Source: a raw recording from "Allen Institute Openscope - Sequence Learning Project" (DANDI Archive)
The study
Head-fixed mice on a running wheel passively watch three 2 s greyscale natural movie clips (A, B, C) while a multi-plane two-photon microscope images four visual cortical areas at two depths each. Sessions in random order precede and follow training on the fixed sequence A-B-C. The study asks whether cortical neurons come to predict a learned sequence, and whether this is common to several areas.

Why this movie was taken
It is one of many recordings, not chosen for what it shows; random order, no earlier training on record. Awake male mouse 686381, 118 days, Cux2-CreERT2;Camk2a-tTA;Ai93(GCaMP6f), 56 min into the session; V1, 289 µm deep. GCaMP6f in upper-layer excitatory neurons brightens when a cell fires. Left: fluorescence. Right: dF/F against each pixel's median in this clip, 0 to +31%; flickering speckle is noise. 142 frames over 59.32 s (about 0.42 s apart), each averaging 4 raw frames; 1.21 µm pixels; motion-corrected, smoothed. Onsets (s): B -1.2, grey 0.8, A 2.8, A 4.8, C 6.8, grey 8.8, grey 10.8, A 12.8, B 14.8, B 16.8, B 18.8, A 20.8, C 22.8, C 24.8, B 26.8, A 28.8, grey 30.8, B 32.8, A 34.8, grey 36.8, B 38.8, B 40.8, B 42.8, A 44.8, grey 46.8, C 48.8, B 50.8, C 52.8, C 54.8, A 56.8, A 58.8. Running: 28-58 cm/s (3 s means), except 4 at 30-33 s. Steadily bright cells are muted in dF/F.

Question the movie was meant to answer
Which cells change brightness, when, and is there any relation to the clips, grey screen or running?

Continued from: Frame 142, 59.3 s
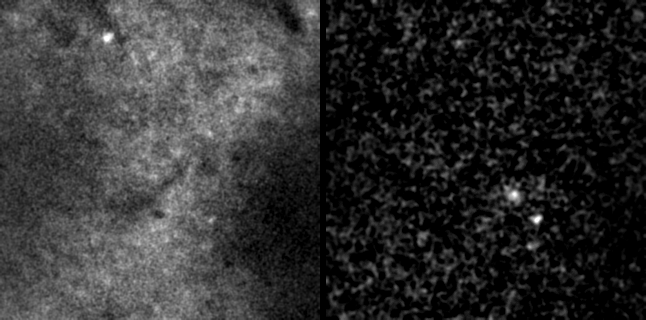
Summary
Upper-layer V1 neurons combine thalamic, recurrent and feedback input. Spikes admit calcium, which brightens GCaMP6f; clearance then dims it, so bursts usually last one to a few frames. Activity stayed sparse, with a changing few somata bright over a fluctuating diffuse signal, probably mostly neuropil.

At 0-1.3 s the active cells turned over during B and into grey, and the network was nearly silent by 2.5 s. Diffuse dF/F then rose and fell with the screen: low in every grey (lowest 10.1, 37.4 and 48.0 s), briefly up after the first A's (2.9, 5.0, 13.0 s), up in mid-to-late B (16.4, 18.1, 33.7, 42.1, 52.2 s) and up early in most C's (strongest 23.6 s). Late A was usually quiet. A cell below the upper-right vessel shadow fired late in three A's (4.6, 6.7, 14.3 s), but also in B (0.0 s) and C (8.4 s). A right-of-centre cell burst as four B's ended (16.8, 18.9, 40.8, 42.9 s). Cells also fired in grey (9.7, 11.4, 31.6, 38.7 s). A few fired at the last switch between A's (58.9-59.3 s).

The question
The movie shows clearly which cells brighten and when, and gives a partial answer on clips. The most repeatable cells are modest ones. A cell near the right edge rose 9-22% above its surroundings late (1.3-1.8 s) in eight of ten B's and at that phase of no other clip; a top-right corner cell did so more weakly. A top-left cell rose 0.2-0.4 s into five of six C's. A cell below the central vessel shadow fired 1.2-1.3 s into four of six C's (8.0, 24.0, 26.1, 56.0 s), but also in A (21.5, 46.7 s). The brighter right-of-centre cell burst at four B endings, was faint or silent at the others, and fired once in mid-A (45.9 s). The late-A candidate failed after three trials. In other V1 recordings too, responses to repeated natural clips are sparse episodes with precise timing but variable gain [PMC8397750].

Diffuse activity relates most clearly to grey versus clip: it averaged below its median in all six greys, about 2.5% lower than during clips. It also differed between clips, mainly because B rises in its middle and A falls late. Neuropil is known to respond more reliably than neighbouring somata [PMC5519560]. Screen light cannot be excluded.

Running showed no clear relation: diffuse activity did not follow speed across 3 s means, and the only slow period lies mostly under grey. Learned prediction is not tested here.

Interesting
1. The brightest bursts were not the most reliable responses: the right-edge late-B and top-left early-C cells were weak but regular, while the late-A and right-of-centre cells were strong but erratic. The right-of-centre cell burst at the first and second endings of both runs of three B's, but was faint or silent at the third and after isolated B's, so adaptation to repetition alone does not explain it. Confidence is moderate for the regular cells and low for the pattern in runs. Test: extract all traces over the session and compare reliability with amplitude.

2. The diffuse A-onset rise was clear after grey or another A (2.9, 5.0, 13.0 s), modest after one B (21.0 s), and absent or late after others (35.8, 45.4, 57.2 s). Recent drive may suppress the response to A. Confidence is low. Test: compare all A trials by preceding clip, with screen-light controls.

3. A top-edge cell, cut by the field border, burst 0.5-1.3 s into the greys that followed B (1.3-2.1 s) and C (9.3-10.1 s), but only weakly in greys after A (32.0, 47.5 s). It may be an offset response that depends on the preceding clip. Confidence is low, from two strong trials. Test: align its trace to every clip-to-grey switch by clip.

